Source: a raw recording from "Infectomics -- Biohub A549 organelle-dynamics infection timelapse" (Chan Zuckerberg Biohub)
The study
Live A549 human lung adenocarcinoma cells carrying fluorescent reporters are imaged in 3D over time on Mantis, a combined label-free and light-sheet microscope, to follow organelles during infection. With this marker, the archive holds 9 uninfected fields (one well) and 45 fields with Zika virus at MOI 5 (five wells).

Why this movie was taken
It is one of the Zika fields (MOI 5, well B2), not chosen for what it shows, and may be uneventful. Left panel: fluorescence, green = SEC61B (endoplasmic reticulum), magenta = pAL17 (viral infection reporter). The record does not explain how pAL17 works; from general knowledge, flavivirus sensors of this kind are ER-anchored and move into the nucleus once cut by the viral protease. Right panel: label-free phase of the same field, one plane. 57 frames, 30 min apart, from 5 h to 33 h after infection (taking the archive's hours post perturbation as the first frame); frame 9 is empty and black. 0.260 µm per pixel. Fluorescence is a projection that may miss part of the cells' depth, shown with gamma 0.7; bright parts can saturate. No bleaching, drift or focus correction.

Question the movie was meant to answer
Do the ER marker, the reporter's location and brightness, and cell shape or number change over these hours, and if so when and in which cells?

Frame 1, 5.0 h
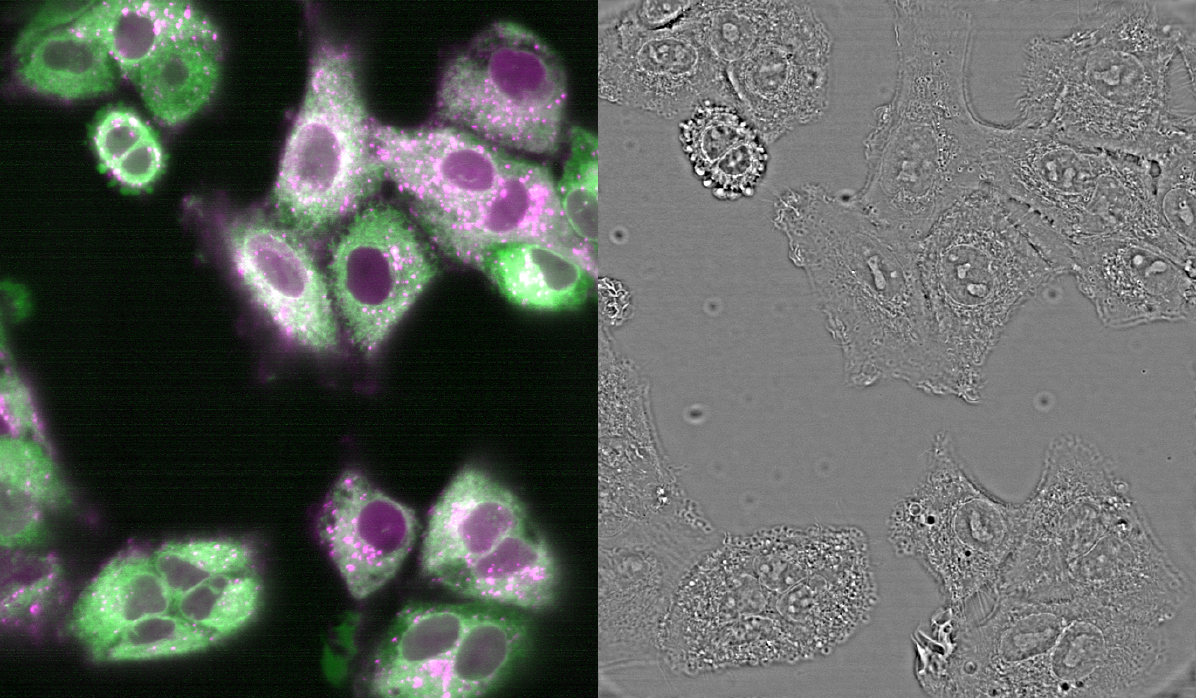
These A549 lung epithelial cells carry SEC61B, a membrane subunit of the translocon through which new proteins enter the ER, so the marker outlines the ER network and the nuclear envelope continuous with it. Zika virus should depend on that same membrane: in other work its RNA genome is translated there into a polyprotein, cut partly by the viral NS2B-NS3 protease, and copied in pockets of remodelled ER. The pAL17 reporter probably senses that protease, as a published ER-anchored reporter does by moving to the nucleus once cut (PMC9640912).

At 5 h most cells look healthy: they are flat and spread, with prominent nucleoli in phase and SEC61B filling the cytoplasm around dark nuclei. One SEC61B-rich cell already has a bright ER mass beside its nucleus, but uninfected fields of the same experiment contain such cells too, so it is no sign of infection by itself. pAL17 sits in a diffuse cytoplasmic pool and in bright puncta, perhaps lysosomes or reporter aggregates. Nuclei contain it as well, some conspicuously where the cell expresses a lot, yet typically at only about 0.7 of the cytoplasmic level, the same as in uninfected cells. This is therefore background, and each cell must be judged by its nuclear share rather than its brightness. One tight cluster packs four nuclei together, with faint seams that suggest separate cells. One small, rounded pair, with two nuclear profiles and surface blebs, is either stressed or recently divided; later frames may tell which.

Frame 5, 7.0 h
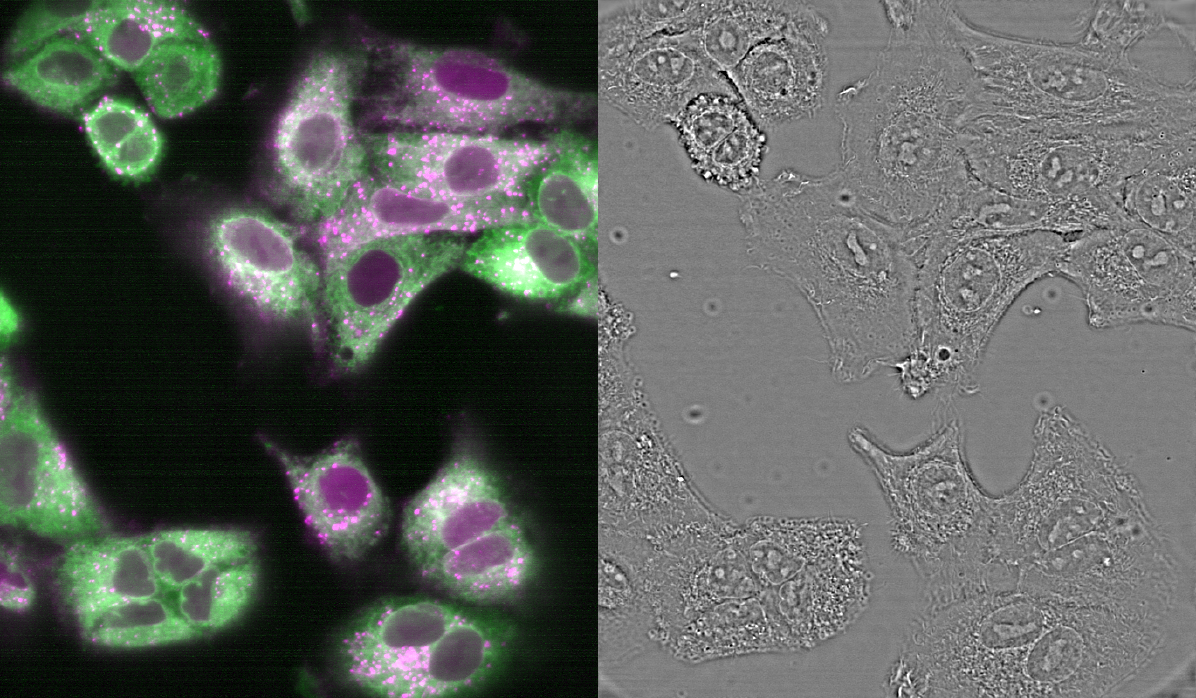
The cells spend these two hours migrating and remodelling their edges, with no sign yet of viral protease activity. Nuclei that held visible pAL17 at 5 h still do and dim ones stay dim, and none clearly exceeds its own cytoplasm, so the early nuclear signal looks like a stable cell-to-cell baseline. SEC61B stays spread in most cells; the SEC61B-rich cell keeps its mass beside the nucleus without enlarging it.

At free edges, actin-driven ruffles probably rise and fold back: transient crests appear in phase, and one cell ends with a round vacuole near its ruffling tip that excludes both markers, perhaps a macropinosome. In the four-nucleus cluster, the SEC61B-bearing nuclear envelopes become more notched, perhaps from cytoskeletal pressure in a crowded space.

The small rounded pair retracts its blebs by 6.5 h, showing a clear straight boundary between two halves, then roughens again. Reversible blebbing fits a living, contractile cortex in two daughter cells better than death. One apparent binucleate cell now looks like two overlapping cells, as its nuclei have moved apart.

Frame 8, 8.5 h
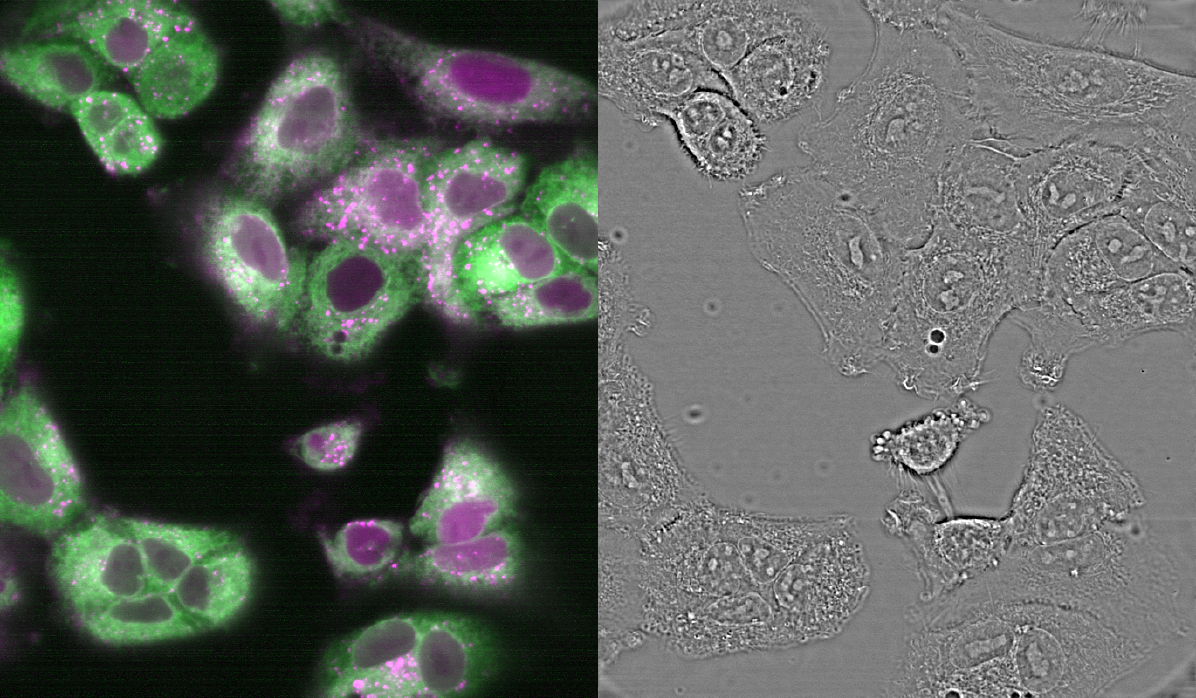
One lone cell with a conspicuously pAL17-containing nucleus divides, so the cell cycle is still running 8 h after infection. It draws in its arms, and at 8.0 h it is a smooth sphere held by retraction fibres, with pAL17 no longer confined to a nucleus, as expected once the envelope opens. By 8.5 h two daughters have separated, still joined by thin strands, one of them blebbing. pAL17 is already nuclear again, clearly in one daughter and less distinctly in the smaller one. That looks like rapid re-import of a soluble reporter pool, not new cleavage.

The SEC61B-rich cell's mass becomes narrower beside its nucleus as the cell shortens, so crowding could explain it as well as viral ER remodelling. Its nuclear pAL17 has, however, climbed from about half the cytoplasmic level at 5 h to rough equality, a first hint of reporter entry that is still close to the uninfected range.

The ruffling cell now holds two marker-free vacuoles nearer its nucleus, strengthening the macropinosome idea. The clustered nuclei have lost their notches, so that deformation was reversible.

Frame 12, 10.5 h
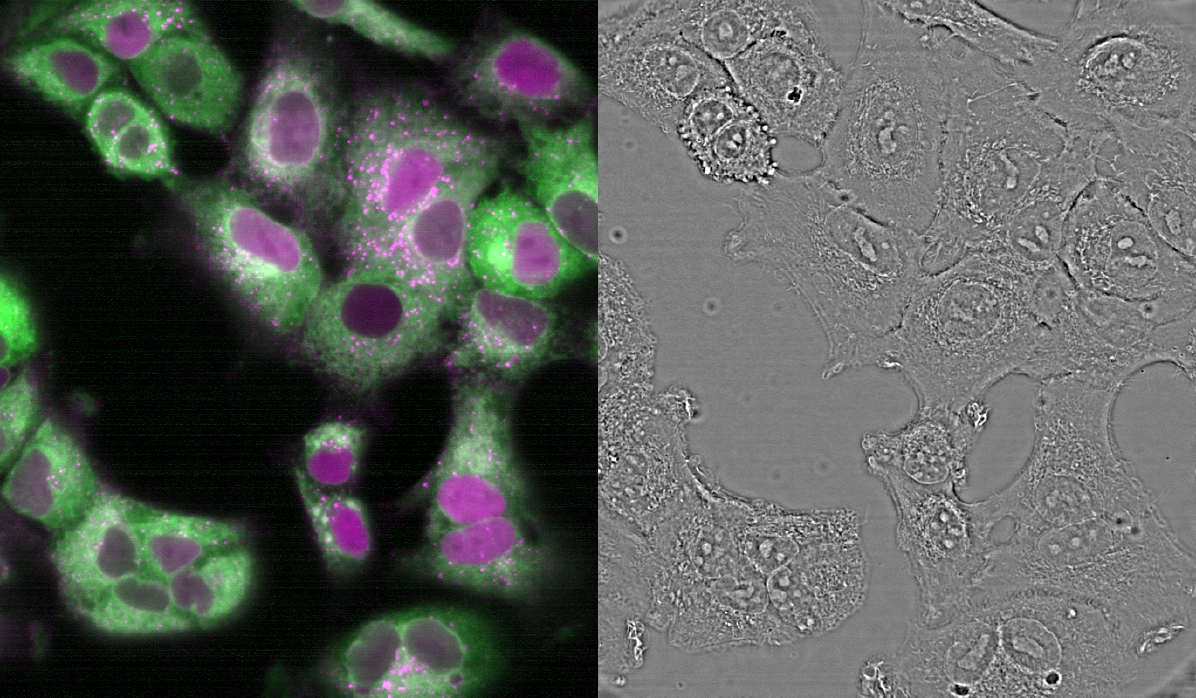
PAL17 now concentrates in a first set of nuclei beyond anything seen without virus, the earliest good sign of protease activity. The SEC61B-rich cell's nucleus reaches nearly twice its cytoplasmic level by 10.5 h, the paired nuclei beside the daughters about 1.7 times, and another nucleus near the top about 1.9 times; nuclei in uninfected fields stay below their cytoplasm over these hours. The nucleus of the puncta-rich cell brightens too as that cell spreads. Onset near 10 h fits a related reporter, which began to move about 8 h after dengue infection (PMC9640912). The low-pAL17 cell that held the vacuoles, the neighbour beneath the SEC61B-rich cell and most of the cluster stay near baseline.

Both daughters complete their return to interphase: they flatten, nucleoli become distinct, and pAL17 fills both nuclei by 9.5 h, including the smaller one's. Re-import explains the speed, but by 10.5 h their nuclei hold more than twice the cytoplasmic level, whereas the parent's nucleus only matched its cytoplasm at 7.5 h, so new cleavage has probably added to it.

The SEC61B-rich cell keeps its juxtanuclear ER mass while rounding, so crowding or early viral remodelling remain possible. The two vacuoles shrink to small granules and vanish, as maturing macropinosomes would. Spreading cells now bridge the gap between patches, so motility persists.

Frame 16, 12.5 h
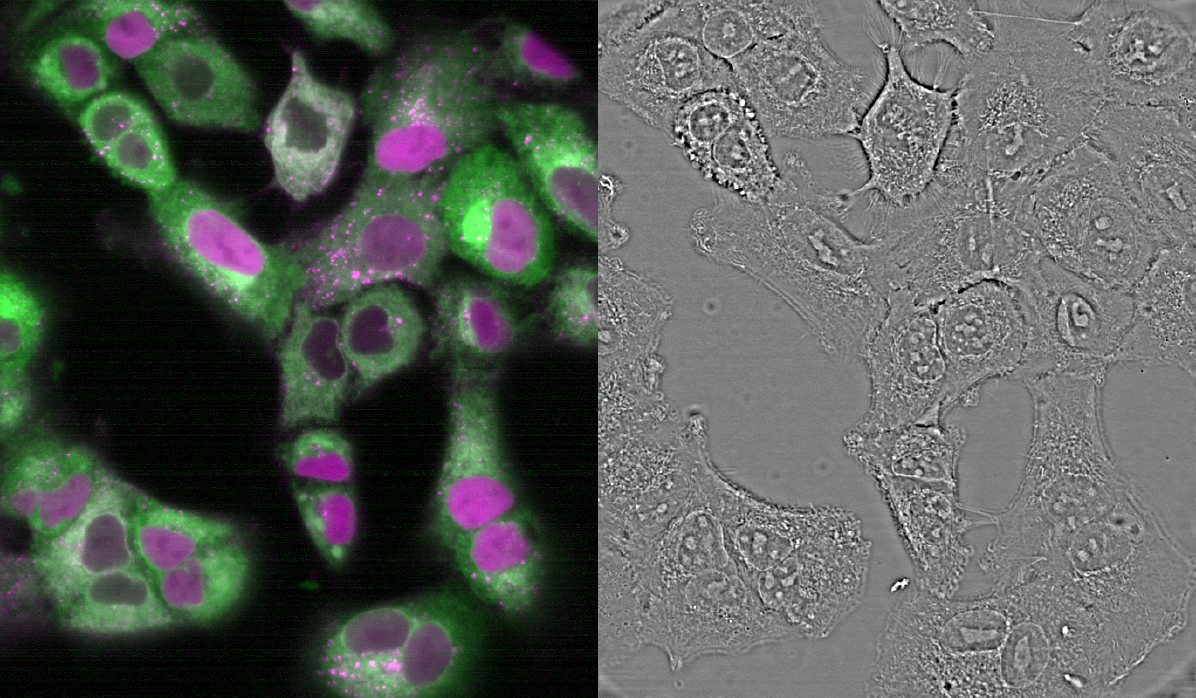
The cells are still cycling 12 h after infection, while several strengthen an infection-like pattern. A cell with almost no nuclear pAL17 loses its nuclear outline by 11.0 h and splits into two rounded daughters by 11.5 h. By 12.5 h they have flattened around kidney-shaped nuclei that still hold less pAL17 than the cytoplasm, so division alone does not load the reporter. A neighbour contracts onto retraction fibres at 12.5 h, and its pAL17 leaves the nucleus for the cytoplasm, fitting envelope breakdown at mitotic entry.

The SEC61B-rich cell's juxtanuclear ER mass brightens, compacts and indents the nucleus even as the cell flattens, weakening the crowding explanation. A second, elongated cell at the edge of the open gap strengthens its own ER patch while its nuclear pAL17 rises from about equal to the cytoplasm to 1.7 times as much. In other work, Zika gathers replication membranes into dense ER masses beside the nucleus (PMC10754076), so these are probably early infections.

Within the four-nucleus cluster, two nuclei gain pAL17 while their neighbours stay low, as expected of separate cells that do not share cytoplasm.

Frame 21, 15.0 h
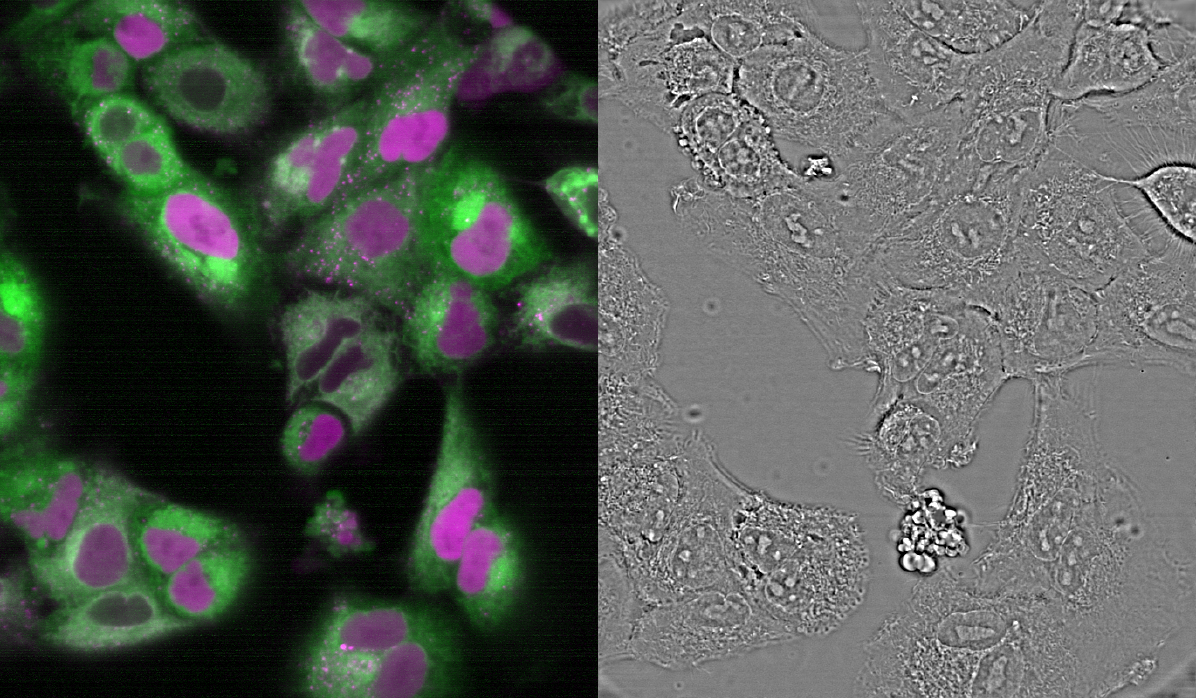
Cell death and stronger signs of infection now appear together. One daughter of the cell that was dividing at 8.0 h, intact at 14.5 h, is a cluster of bleb-like bodies at 15.0 h, with both markers broken into fragments. Collapse within 30 min suggests apoptosis. No ER mass preceded it, but by 14.5 h its nucleus held over three times the cytoplasmic pAL17, far outside the uninfected range, so infection is a likely though unproven cause. Its sibling rounds up but keeps a discrete pAL17-positive nucleus.

The cell entering mitosis at 12.5 h has divided by 13.0 h. pAL17 returns to both daughters' nuclei by 13.5 h, and these become lobed, perhaps from imperfect nuclear reassembly. The earlier low-pAL17 daughters stay low, although their nuclei lengthen side by side.

The SEC61B-rich cell and the elongated gap-edge cell keep their juxtanuclear ER masses, and the former's nuclear pAL17 strengthens to more than three times its cytoplasm, supporting infection. One previously low nucleus in the cluster also gains pAL17. At the field edges two cells contract: one, near the top, fills its cytoplasm with pAL17 by 15.0 h, as in mitosis or a breach of the nuclear envelope; the other, SEC61B-rich, retracts onto fibres, entering either mitosis or death.

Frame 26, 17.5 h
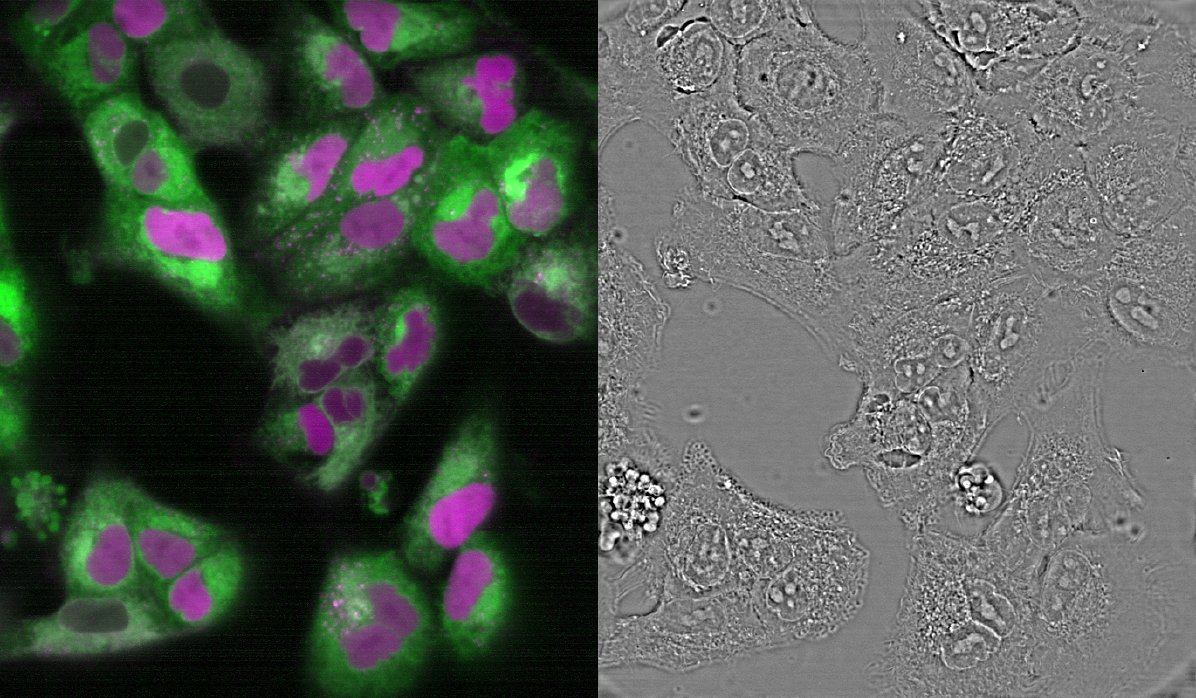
More cells now combine nuclear pAL17 with a compact ER mass, strengthening the case that infection is advancing at its own pace in each cell. The SEC61B-rich cell's nucleus folds deeply around its ER mass, and the neighbour beneath it gathers a brighter ER patch against a bending nucleus. The retracted edge cell survives: it is round at 15.5 h with clumped SEC61B, regains a clear pAL17-positive nucleus by 16.0 h, then spreads with a large juxtanuclear ER mass. Mitotic exit is possible, but no sister is visible; rounding alone could also have concentrated its ER. The top cell that lost nuclear pAL17 at 15.0 h refills its nucleus by 15.5 h, and the nucleus then becomes lobed.

A pAL17-positive cell at the edge of the cluster breaks into bleb-like bodies between 16.5 and 17.0 h, probably by apoptosis, without a clear ER mass beforehand. The earlier dead cell's sibling respreads instead.

The low-pAL17 daughters' nuclei become strongly constricted or curled. The constricted one still holds no more pAL17 than its cytoplasm, so deformation alone does not draw the reporter in; the curled one has begun to pass its cytoplasm, although a folded, thicker nucleus could exaggerate that. The paired nuclei separate into two distinct cells.

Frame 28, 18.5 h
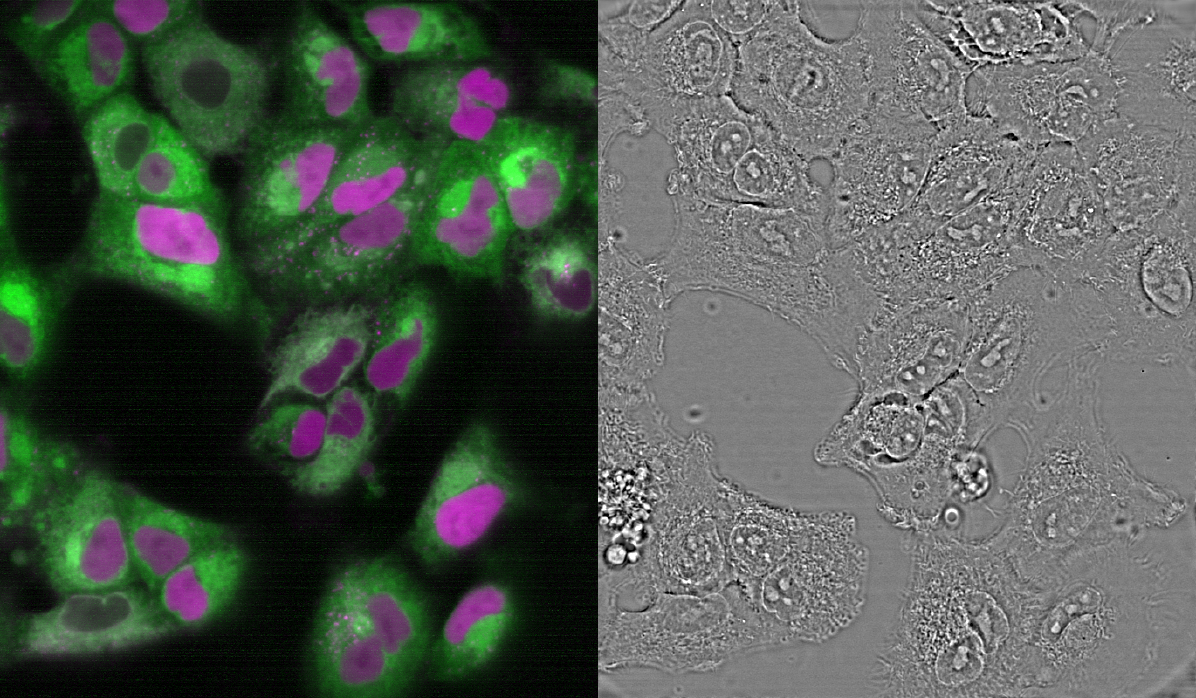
PAL17 quietly starts to enter nuclei that had stayed low for 13 h, while ER reorganisation carries on cell by cell with no new death. In both low-pAL17 daughters the nucleus passes its own cytoplasm by 18.5 h, at about 1.2 and 1.5 times its level compared with 0.6–0.8 at 15 h. This is not mitotic re-import, since they divided 7 h earlier, so late protease activity is probable.

In the lower cell pair, one pAL17-positive nucleus bends into a crescent around a strengthening SEC61B patch, as the earlier suspected infections did. The spindle-shaped neighbour beneath the SEC61B-rich cell does the reverse: its nucleus lengthens and its ER patch thins toward one end, so these masses are not fixed. A low-pAL17 cell at the field edge contracts, drawing SEC61B and cytoplasmic pAL17 into a dense patch against its nucleus. Its nucleus has gained little, so crowding during contraction explains this as well as infection does.

The daughters' nuclei also relax: the constricted one regains a broad, continuous outline, while the curled one rounds out and keeps a crease, so the constriction was reversible.

A neighbour spreads into view among the dead cell's fragments, which loosen and scatter. It may be engulfing or simply displacing them; uptake is not resolved.

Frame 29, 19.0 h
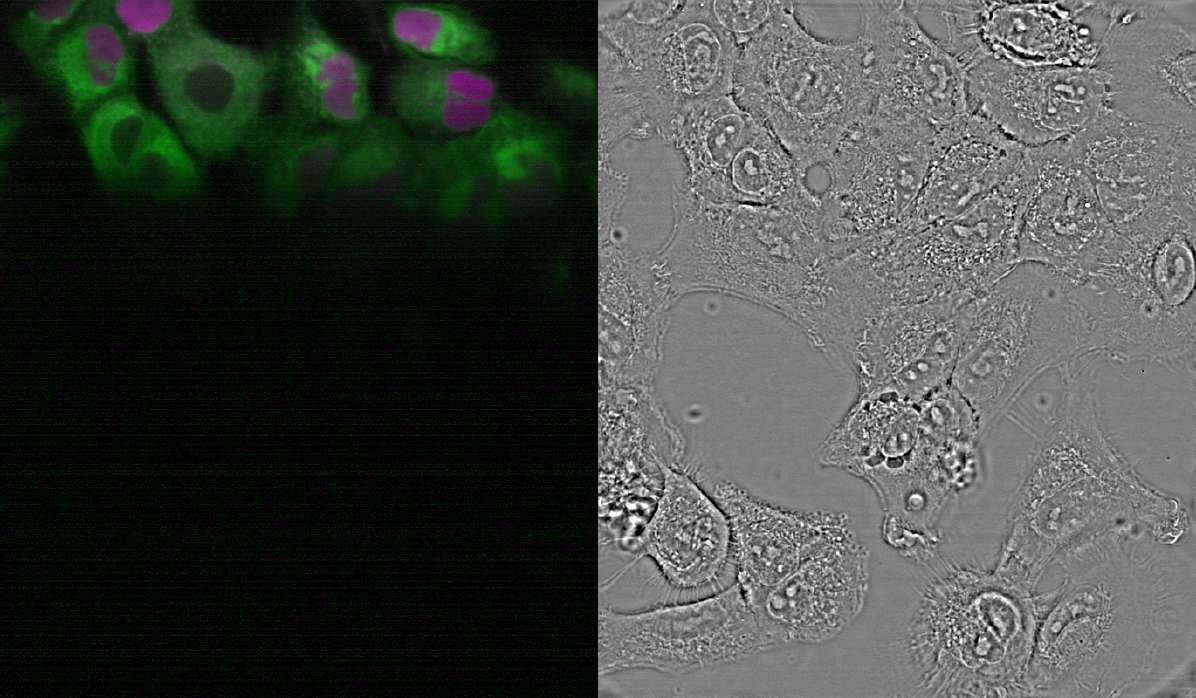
The cells remain attached and motile at 19 h. SEC61B and pAL17 go dark across most of the field while phase still shows intact cells there, so this is lost fluorescence imaging, not reporter loss or death. Where both markers remain readable, in the upper cells, little changes: pAL17-positive nuclei stay positive, and the large low-pAL17 cell keeps its dark nucleus, so no new protease activity is evident.

Phase shows two contractions. One cell in the lower group pulls away from its neighbours onto retraction fibres, and the paired-nucleus cell at the bottom draws in its margin to leave a radial fringe. Both keep visible nuclear outlines, which argues against completed mitotic entry; early rounding, stress and simple motility all remain possible.

Beside the cluster, the dead cell's fragments press closer to a neighbour, which now has several round bodies near its nucleus and another in its ruffled extension. That makes uptake of debris more plausible, though vacuoles or overlying debris would look similar.

